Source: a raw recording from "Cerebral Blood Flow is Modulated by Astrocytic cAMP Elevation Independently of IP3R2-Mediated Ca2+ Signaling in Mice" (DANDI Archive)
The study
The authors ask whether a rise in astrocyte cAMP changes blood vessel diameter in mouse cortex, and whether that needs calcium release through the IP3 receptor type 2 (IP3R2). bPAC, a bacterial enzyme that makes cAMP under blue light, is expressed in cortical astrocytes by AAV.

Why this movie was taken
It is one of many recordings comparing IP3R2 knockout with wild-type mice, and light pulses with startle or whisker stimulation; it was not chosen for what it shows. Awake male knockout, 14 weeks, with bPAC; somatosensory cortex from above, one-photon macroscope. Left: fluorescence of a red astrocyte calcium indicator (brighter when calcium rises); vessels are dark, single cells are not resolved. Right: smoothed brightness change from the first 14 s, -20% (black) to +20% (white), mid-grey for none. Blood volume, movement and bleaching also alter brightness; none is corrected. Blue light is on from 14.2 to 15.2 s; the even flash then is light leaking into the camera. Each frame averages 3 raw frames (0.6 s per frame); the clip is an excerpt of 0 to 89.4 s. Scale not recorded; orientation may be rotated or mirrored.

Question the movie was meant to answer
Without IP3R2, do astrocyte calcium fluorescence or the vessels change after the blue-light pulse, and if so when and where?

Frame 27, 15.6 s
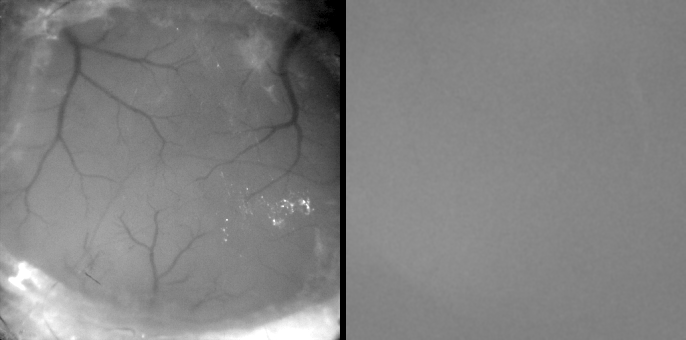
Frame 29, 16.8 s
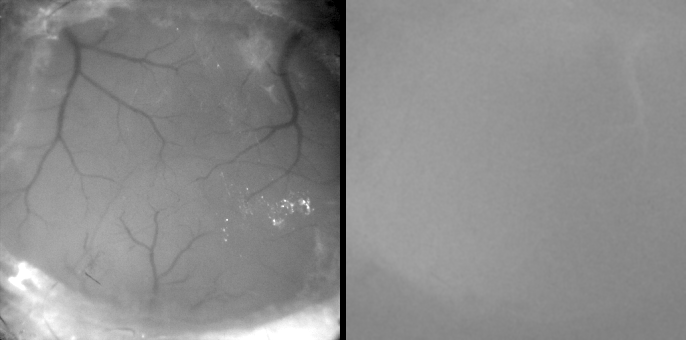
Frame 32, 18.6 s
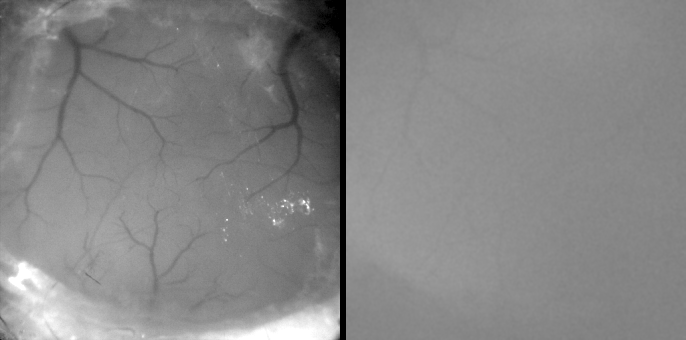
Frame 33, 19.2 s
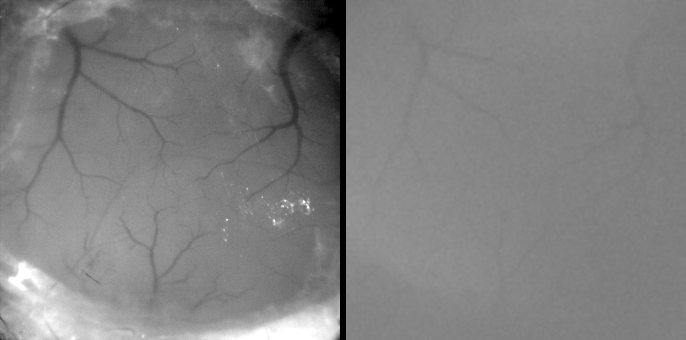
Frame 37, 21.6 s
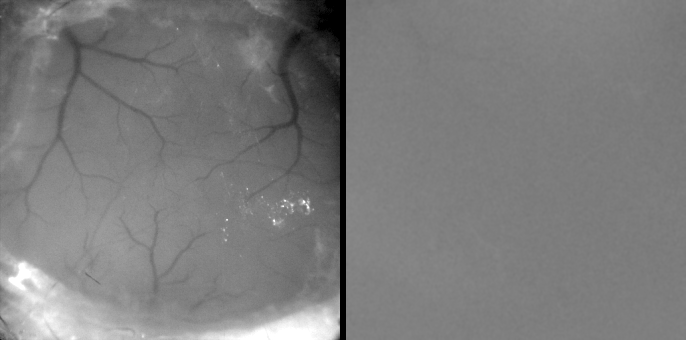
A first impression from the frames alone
Astrocyte indicator fluorescence keeps rising for about 2 s after the blue light ends, although IP3R2 is absent. Seen: once the leaked light has gone (15.6 s), the cortex averages about 1% above baseline, climbs to about 3.6% at 17.4 s (nearly 6% locally) and is back within about 1% by 21.6 s. This is more than twice any swing before the pulse. Established: IP3R2 is the main astrocytic store-release route, and some red indicators brighten after blue light but decay within about a second. Inference: growth after light-off fits poorly with leak or simple dye photoactivation, so calcium through another route (membrane entry, another store, or a cAMP-dependent step) is possible. The return to baseline in about 4 s is also unexpected if cAMP outlasts the pulse by tens of seconds, and would suggest a response to the rise in cAMP rather than its level, or an arousal transient. Blood and movement are uncorrected.

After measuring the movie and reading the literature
Cortex glow outlasts light pulse without IP3R2
In two of three mice lacking the main astrocyte calcium-release channel, the red calcium signal over the cortex kept brightening for one to two seconds after a blue flash, but the cause is untested: the movies cannot separate a cAMP effect from the mouse noticing the light, dye photochemistry or blood changes.

The cause of this signal could not be tested: no movie lacks bPAC, shields the eyes, or uses a calcium-insensitive dye. What is seen is a brightening that grows after the light ends in 3 of 5 light-pulse recordings, from 2 of 3 knockout mice. The third knockout and the single wild type lack it, so nothing can be said about genotype.

In the main movie the cortex is 1.2% above baseline in the first dark frame, reaches 3.5% at 17.4 s (5.4% on the left) and has returned by 21.6 s. The leak fits exactly five lit raw frames, both panels agree, sideways shift is below a tenth of a pixel, and three-frame averaging cannot build a rise across three frames. The first reader overstated its size: whole-cortex growth, 2.35%, barely exceeds the largest spontaneous rise, 2.23%; only the left side clearly does. The signal then falls to about -2%.

In this movie the growth resembles the mouse's own spontaneous brightenings in map (r 0.78-0.89) and in how strongly vessels share in it (ratio 1.12 against 1.07-1.24). That suits a brain-wide response to noticing the flash, but it also leaves a chance event possible here. Opsin-free awake mice in a closely related set-up respond to the LED, which the authors put down to seeing it, and this mouse brightens at five regular times in its startle session, though only by 0.5-0.8%.

The other two recordings speak against that reading. In 101 and 085 tissue brightens more than vessels (ratios 0.78, 0.82), unlike every spontaneous event measured there; 101 grows 5.1% against a spontaneous maximum of 2.85%; and growth correlates with absolute leak (0.66, 0.72). Yet once the spontaneous map is controlled, growth does not follow relative leak in any of the three (-0.66, -0.07, 0.02), against a locally light-driven effect. Sharpness also changes beyond its pre-pulse range in 101 and 085, so focus or vessel contrast may contribute.

The elevation in the first dark frame, 5 of 5, may include dye photoactivation: R-GECO1 relaxes with 0.56-1.01 s, but the indicator here is unnamed, and this part also matches the spontaneous maps.

The first reader was right that leak cannot explain growth after light-off. Calcium by a cAMP-dependent route is one option among several. Residual calcium events in these knockouts are already known. The source paper could not be opened and may plot this. I rate it a modest lead; the deciding control is the same pulse, eyes shielded, in knockouts with the indicator but no bPAC.

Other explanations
BPAC/cAMP-driven astrocyte calcium by an IP3R2-independent route, about 27%. For: time-locked in 3 of 5; in 101 far above spontaneous (left 6.6%, 0 of 121 windows); tissue-weighted in 101 and 085, against simple blood clearing. Against: absent in knockout 114 and the wild type, both with bPAC; growth does not follow relative leak once the spontaneous map is controlled; main-movie growth looks spontaneous-like; no bPAC-free control.

Dye photochemistry alone, about 12% for the growth; about 50% for a share of the first-frame elevation. For: R-GECO1 photoactivates with 488 nm light, time constants 0.56-1.01 s, and with calcium the transient is a decrease, so recovery from darkening could mimic growth. Against: growth lasts about 2 s in some recordings and is absent in others under a pulse of the same length; indicator not named.

Blood volume, focus or movement, about 14%. For: uncorrected; main-movie growth has vessels rising slightly more than tissue (1.12), and sharpness leaves its pre-pulse range in 101 and 085. Against: sideways shift at most 0.08 px in the main movie; tissue exceeds vessels in 101 and 085.

Chance spontaneous event, about 2% as an account of all three movies. For the main movie alone it is not excluded: its growth is spontaneous-like in size, map and vessel ratio.

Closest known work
Nearest: PMC10487464 (opened, passages read; Vittani among its authors per the reference). Same: awake, thinned skull, macroscope, blue LED on cortex; controls without the opsin dilated 17.9% against 14.5%, attributed to seeing the light. Differs: Gq opsin, vessel plasma label, no knockout, no red calcium signal in the awake part. Left as new: only the delayed red-indicator growth in 2 of 3 IP3R2 knockouts with bPAC, cause open, and possibly in the unread source paper.
PMC3586699 (opened, passages): R-GECO1 blue-light photoactivation in protein and worms.
PMC4846379 (opened, passages): jRGECO1a photoswitches independently of calcium; jRCaMP1a does not.
PMC12293227 (opened, passages): small residual astrocyte calcium events in awake Itpr2-/- mice; no light or cAMP.
PMC4169180 (opened, passages): opto-beta2AR and calcium in cultured astrocytes, EPAC to PLC suggested; not bPAC, IP3R2 present.
PMC12554215 (opened, passages): red-light PAC in cortical astrocytes, LTP kept in IP3R2-/-, haemodynamic increases; no equivalent calcium trace in the passages read.
PMC6981284 (opened, passages): air-puff startle raises astrocyte calcium, not detectably cAMP.
PMC11543908 (opened, passages): opsin-free cortical illumination, 473 nm included, evokes neuronal responses through the retina.

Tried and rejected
Residual leak in the first dark frame: rejected by the 3:2 leak ratio. Display scaling: panels agree. Averaging or excerpting as the source: cannot create three rising frames. Sideways motion: at most 0.08 px in the main movie; 114 shifts 0.4 px at the pulse, so its vessel edges are not trusted. A fit with early and spontaneous maps: the maps correlate at 0.5-0.94, coefficients not used. Startle map: uninformative, poor registration. 'Growth is just a spontaneous-type event in all movies': rejected for 101 and 085 by the vessel/tissue ratio, kept for the main movie. The leak map is only a proxy for blue dose (relative leak varies by 7-9%), so map tests are weak. Genotype contrast: one wild type, no claim.

